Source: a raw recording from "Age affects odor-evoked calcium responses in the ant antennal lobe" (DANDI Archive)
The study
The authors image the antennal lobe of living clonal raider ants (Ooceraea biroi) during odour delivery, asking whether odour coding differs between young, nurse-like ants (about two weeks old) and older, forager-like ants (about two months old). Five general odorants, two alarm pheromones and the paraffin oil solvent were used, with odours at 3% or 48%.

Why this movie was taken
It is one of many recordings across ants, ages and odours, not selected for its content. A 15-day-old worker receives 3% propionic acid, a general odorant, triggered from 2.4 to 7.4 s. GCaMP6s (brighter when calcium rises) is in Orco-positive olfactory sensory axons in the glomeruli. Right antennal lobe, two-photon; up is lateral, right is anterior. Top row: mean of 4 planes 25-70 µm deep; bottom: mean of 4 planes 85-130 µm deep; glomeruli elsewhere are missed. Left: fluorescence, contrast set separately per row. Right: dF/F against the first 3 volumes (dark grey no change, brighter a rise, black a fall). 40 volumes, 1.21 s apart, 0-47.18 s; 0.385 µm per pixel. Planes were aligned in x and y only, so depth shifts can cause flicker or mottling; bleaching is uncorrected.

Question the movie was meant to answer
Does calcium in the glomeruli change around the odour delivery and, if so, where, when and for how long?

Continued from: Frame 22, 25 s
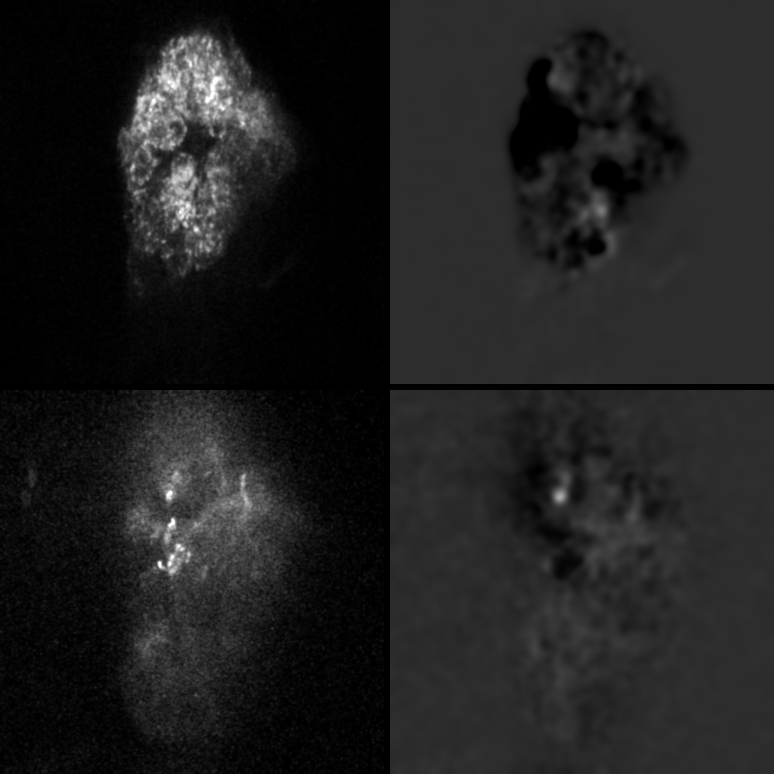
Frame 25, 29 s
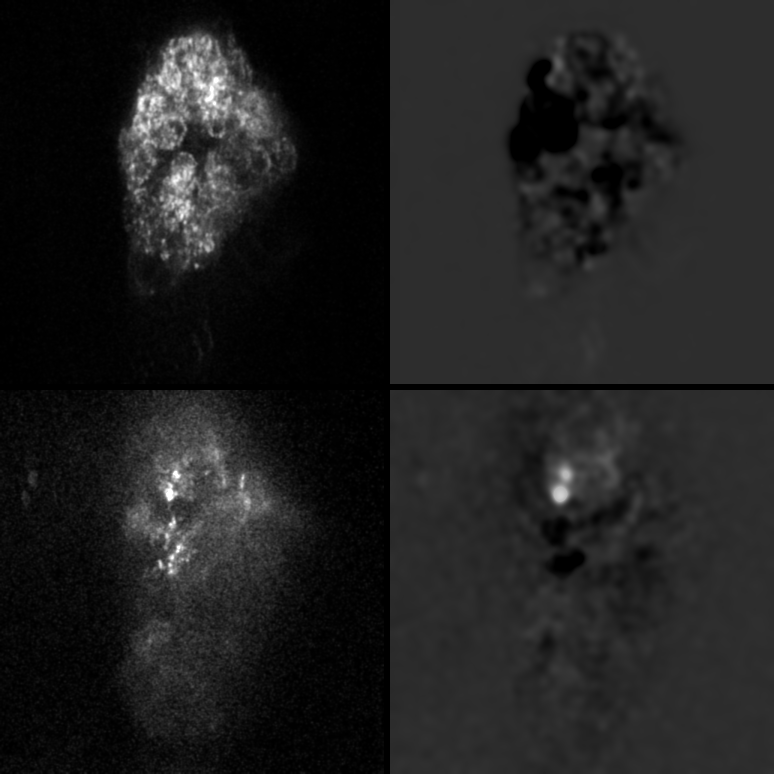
The lateral terminals in the deeper planes recover in one step at 26.6 s and stay bright through 29.0 s, about 22 s after the odour trigger ended. The loss at 25.4 s therefore lasted only one volume and was not the end of a firing bout, as I had allowed. Calcium clearance and GCaMP6s's slow decay make so brief a dip hard to explain by activity, whereas axons leaving and re-entering focus fit easily.

The same two beads return while the compact cluster just medial to them breaks into scattered spots, so that its lateral and medial halves now both read as sharp losses, roughly a fifth below baseline. A cluster that dims as it changes form was probably cut at a different level from baseline, though bleaching of these brightest axons may add to the loss. A rounded, glomerulus-sized area anterior to the beads also rises faintly for three volumes; spontaneous input is possible, but it appears with the same shift.

By 29.0 s, shallow anterior glomeruli show clear rings and strands reappear outside the medial end, so the lobe is still moving. The posterior flank remains about 30% below baseline.

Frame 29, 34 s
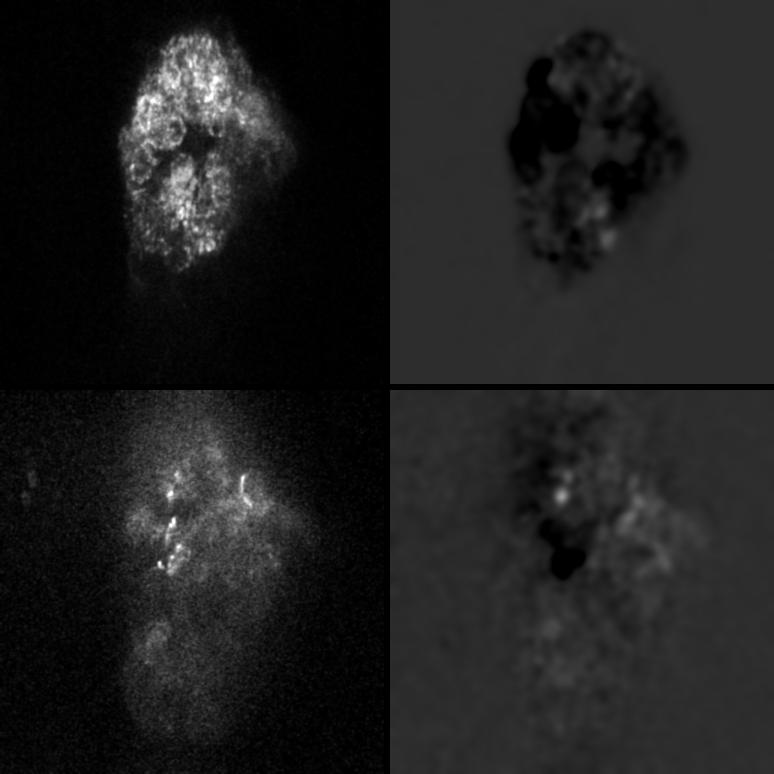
The deeper planes now flicker from volume to volume, more like a lobe rocking in depth than terminals responding. At 31.5 and again at 33.9 s, deep anterior tissue brightens and the deep medial glomerulus lightens; at 32.7 s, between them, both gains fade, the medial glomerulus reverts to a dark spot and strands reappear outside the lobe. The shallow planes do not mirror this fully: anterior glomeruli lose their bright rims at 31.5 s and stay below baseline through 33.9 s. Glomeruli sinking and returning explain only the first exchange neatly, so tilt or deformation probably adds to it. Rhythmic muscle contraction or haemolymph pumping could drive the motion, but one volume per 1.21 s may misrepresent a faster rhythm.

The lateral terminals stay bright through 31.5 s, weaken at 32.7 s, then drop at 33.9 s to two small beads in the same places. A falling calcium signal is possible, but the compact cluster beside them sharpens into thin processes and its loss spreads in that volume. The rounded area anterior to them also fades, over 26 s after the trigger ended, so neither follows propionic acid timing.

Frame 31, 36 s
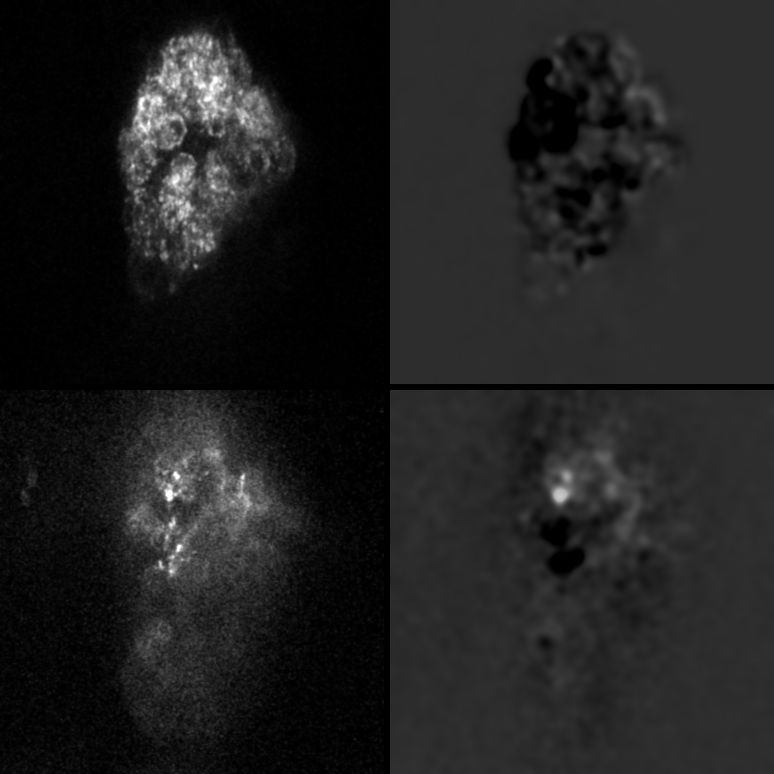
The lobe swings back in depth over two volumes. As shallow anterior glomeruli climb from below baseline to faint bright rims by 36.3 s, deep anterior tissue loses its gain and the deep medial glomerulus reverts to a dark spot. A faint outline also reappears beyond the shallow lobe's medial-posterior end, while the medial patch that was above baseline disappears. These paired exchanges fit glomeruli rising out of the lower planes, and their slower course argues against a fixed volume-by-volume rhythm.

The lateral terminals brighten stepwise in the same two beads, nearly 29 s after the odour trigger ended. The rounded area anterior to them returns too, strongest around its margin, as expected if a terminal-rich rind enters the planes. Spontaneous firing could contribute, but their joint fading and recovery with the lobe's position favours movement over propionic acid. The posterior flank stays well below baseline, little affected by the swing.

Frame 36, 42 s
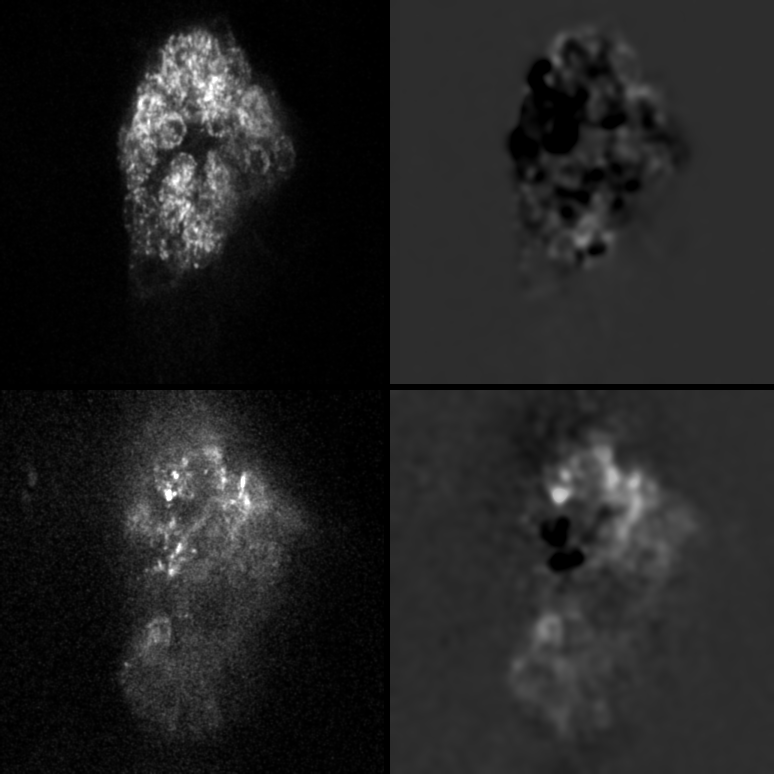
The lobe makes another abrupt shift: at 42.3 s, about 35 s after the odour trigger ended, the deeper planes show their broadest gain of the last several volumes. Anterior terminals change little from 37.5 to 41.1 s, then jump to about 40% above baseline in one volume, with strands that were already present becoming sharper. The deep medial glomerulus passes from a dark spot at 37.5 s to a bright ring at 42.3 s, and the outline of neighbouring medial tissue rises with it. Rinds emerging this way suggest glomeruli entering the planes.

The shallow planes do not show the opposite loss. The anterior glomeruli are darkest at 37.5 and 41.1 s but partly recover at 42.3 s, while a medial patch stays above baseline from 39.9 s. Simple sinking is therefore too tidy; tilt or deformation fits better, and some spontaneous input cannot be excluded.

The lateral terminals keep their two bright beads in all volumes, showing no decay tied to propionic acid. The posterior flank remains more than a quarter below baseline.

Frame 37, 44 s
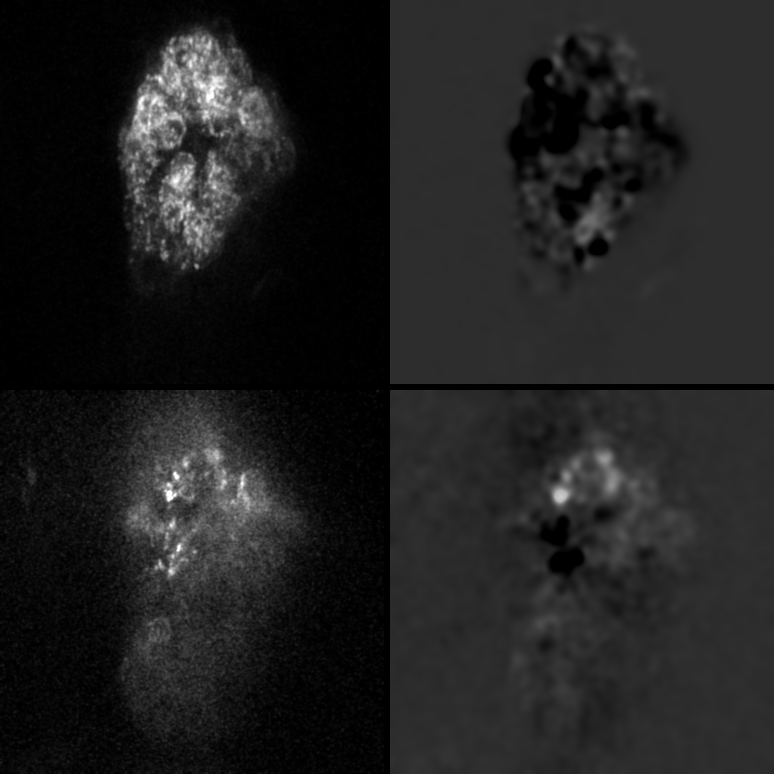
The broad deep gain collapses within one volume, about 36 s after the odour trigger ended, so the lobe did not come to rest at its new depth. The deep anterior terminals lose most of their signal and their sharp strands blur, while the medial glomerulus goes from a bright ring to a faint outline with a dark centre, and its neighbours' rims fade. Terminals ending a burst together could dim this fast, but would keep their form, so loss of focus is likelier.

The shallow anterior glomeruli also dim and lose their ring outlines, as a faint strand reappears outside the lobe. Simple rising should have brightened them, so tilt or deformation again fits better.

The lateral beads and much of the rim of the rounded area anterior to them stay bright, and the compact cluster beside them stays about a quarter below baseline. This region barely joins the shift, consistent with a local, lasting displacement, with bleaching perhaps adding to the cluster's loss; sustained spontaneous input to the beads remains possible, but nothing here follows propionic acid timing.

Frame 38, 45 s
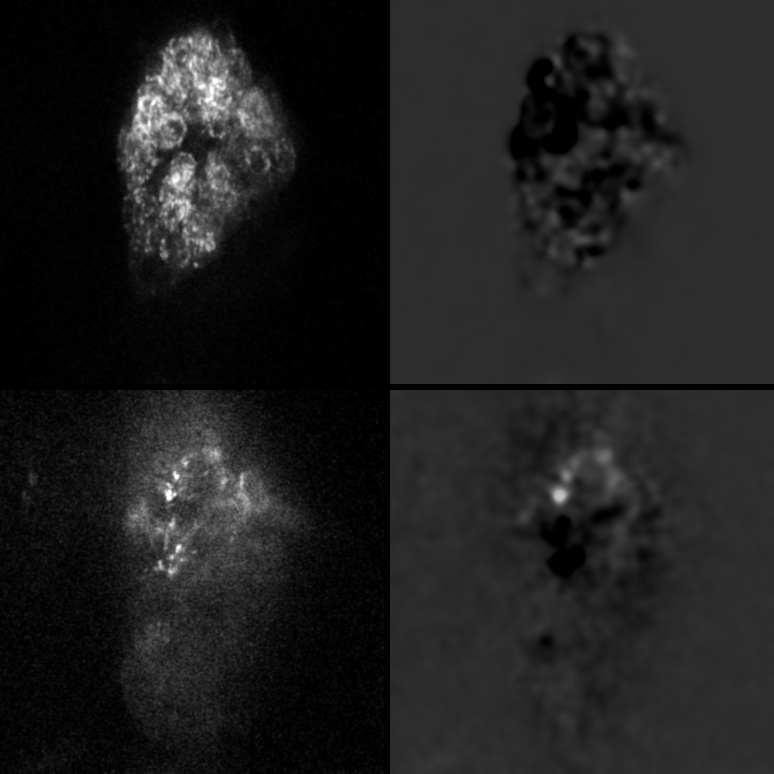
The lobe keeps shifting in depth, about 37 s after the odour trigger ended, and the terminals again show paired exchange rather than coordinated firing. In the shallow planes, anterior glomeruli regain ring outlines and rise to slightly above baseline in places, while the outside strand disappears. In the deeper planes, the anterior tissue slips below baseline and the medial glomerulus loses its outline, leaving a dark spot. These opposite changes fit glomeruli rising out of the lower planes. The shallow recovery lagged the deep collapse by a volume, so tilt probably contributes too. The shallow medial patch also fades towards baseline, which argues against lasting input there.

The lateral beads hold their shape and about three quarters of their signal next to the dimmed compact cluster, but the rim of the rounded area weakens, most on its anterior side. I called this region nearly unaffected by the shift; that now applies only loosely, even to the beads. Sustained spontaneous calcium in them remains possible, but nothing ties it to propionic acid.

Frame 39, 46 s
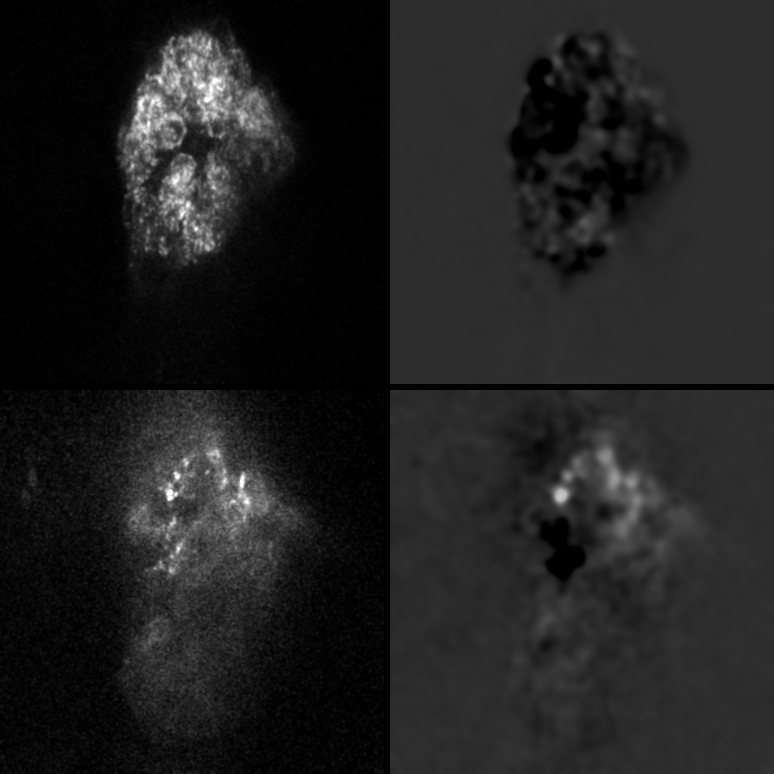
The lobe swings back the other way, about 39 s after the odour trigger ended, reversing the previous volume's pattern in most regions. Deep anterior terminals rise from slightly below baseline to well above it as their strands sharpen, and the anterior margin of the rounded area regains its signal. The deep medial glomerulus's dark spot softens and a faint rim appears beside it. In the shallow planes, glomeruli along the anterior tip lose their rings and fall below baseline, and the medial edge also darkens, though glomeruli further laterally do not fall. Glomeruli sinking into the lower planes, with some tilt, would produce this pairing. Spontaneous firing could brighten the deep terminals, but would not erase outlines above them.

The lateral beads again keep their form and brightness next to the dimmed compact cluster, so whatever holds them above baseline is largely insensitive to this swing. The deep anterior gain resembles that at 42.3 s and returns with no new odour trigger, so equally large changes near the pulse cannot by themselves be credited to propionic acid.

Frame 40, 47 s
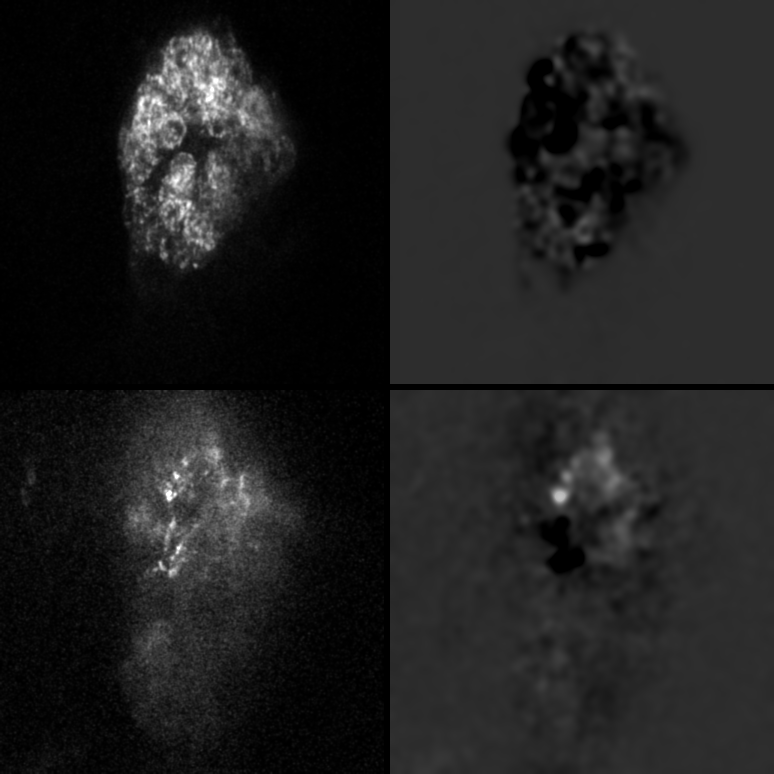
The lobe is still moving as the recording ends, nearly 40 s after the odour trigger stopped. The deep anterior terminals lose most of the gain they had just made and their strands blur, while the compact cluster, now about a quarter dimmer than at rest, is redrawn as elongated processes. Much of the shallow anterior tissue stays below baseline, so tilt fits better than simple rising. The lateral beads stay about 50% above baseline, probably a lasting displacement, though sustained spontaneous calcium remains possible.

Overall, no glomerulus in these planes shows a convincing rise and fall tied to propionic acid. The early lateral brightening came too soon, dipped during the pulse and recurred long afterwards. The change least like movement is a loss: the shallow posterior glomeruli dimmed smoothly from during the pulse to about a third below baseline near 22 s, and are still more than a quarter below. Lowered calcium in these terminals is plausible but unproven. A weak response could also be hidden by movement or lie in unsampled glomeruli. In flies a receptor outside the Orco family, IR75a, responds to propionic acid [PMC10313001]; if ants use similar receptors in neurons lacking Orco, their input would not be seen here.

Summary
Olfactory receptor neurons carry odour information from the antenna to glomeruli in the antennal lobe, where calcium entering their terminals drives transmitter release and brightens GCaMP6s. At rest (0 s), labelled terminals filled the shallow lobe, some as rings, while deeper planes held sparse label and one compact bright cluster. After the trigger at 2.4 s, a deep lateral group brightened through 4.8 s, fell almost to baseline at 6.1 s with the trigger still on, then partly returned. The lobe shifted strongly at 8.5 s. From then on, anterior glomeruli and a deep medial glomerulus repeatedly gained and lost outlines, sometimes with opposite changes in shallow and deep planes, as expected for tissue moving in depth and tilting. The lateral terminals resolved into two beads that faded near 15.7 s, dropped at 25.4 and 33.9 s, recovered, and were still about 50% above baseline at 47 s, while the compact cluster beside them lost about a quarter of its signal. Separately, the shallow posterior glomeruli dimmed smoothly, by 11% at 8.5 s, 25% at 15 s and a third at 22 s, and ended 28% below baseline.

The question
The movie answers this only partly. No rise can be confidently attributed to calcium. The deep lateral group rises between 2.4 and 4.8 s, but in another ant of this study given 48% 3-hexanone, glomeruli respond clearly only from about 7.3 s and fade over roughly 20 s. The lateral signal also dips at 6.1 s and is bright at 10, 22, 36 and 47 s, so it gives no usable response duration. Anterior deep terminals brighten at 8.5 s, but do so again at 21.8, 42.3 and 46 s without another trigger.

The best candidate for a calcium change is a decrease, in the shallow posterior glomeruli, starting during the pulse, steepest between about 8.5 and 17 s, and lasting to the end. It is smooth while the lobe rocks, and outlines are largely kept as it develops. It recurs at similar size in a second propionic acid trial of this ant and in one of another ant; it is about half as large in a further propionic acid ant and in an alarm pheromone trial of this ant. No solvent trial was compared, so odour specificity is open. A weak rise could be hidden by movement or lie in unsampled glomeruli, or in neurons without Orco: in flies, IR75a responds to propionic acid [PMC10313001].

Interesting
1. Several glomeruli appear as rings with dim centres. Sensory endings may occupy the rind, leaving the core to other neurons; in honeybees, sensory axons end in a distinct layer while projection neurons fill the glomerulus [PMC4148592]. I am fairly sure of the rings, less so of the wiring here. Co-labelling sensory axons, projection neurons and synapses, or electron microscopy, would test this.

2. The shallow posterior flank loses about a third of its signal within 20 s. Bleaching should be fastest at the start, and this loss steepened after about 8.5 s; suppressed firing or presynaptic inhibition would fit, but its persistence for 40 s is long for a 5 s pulse, and slow displacement is not excluded. My confidence in inhibition is moderate at best. A calcium-independent second fluorophore, solvent and no-odour trials, and GABA receptor blockers would separate these.

3. The lobe repeatedly rocks or tilts, with strands, perhaps tracheae, appearing outside it. A similar anterior-medial brightening occurs at 8.5 s in two other trials of this ant, so that shift may be a reaction to the stimulus rather than coincidence. Muscle contraction or haemolymph pumping could drive it. I am confident of movement, not its cause. Faster volumetric imaging with video or muscle recordings, comparing odour and solvent trials, would test it.

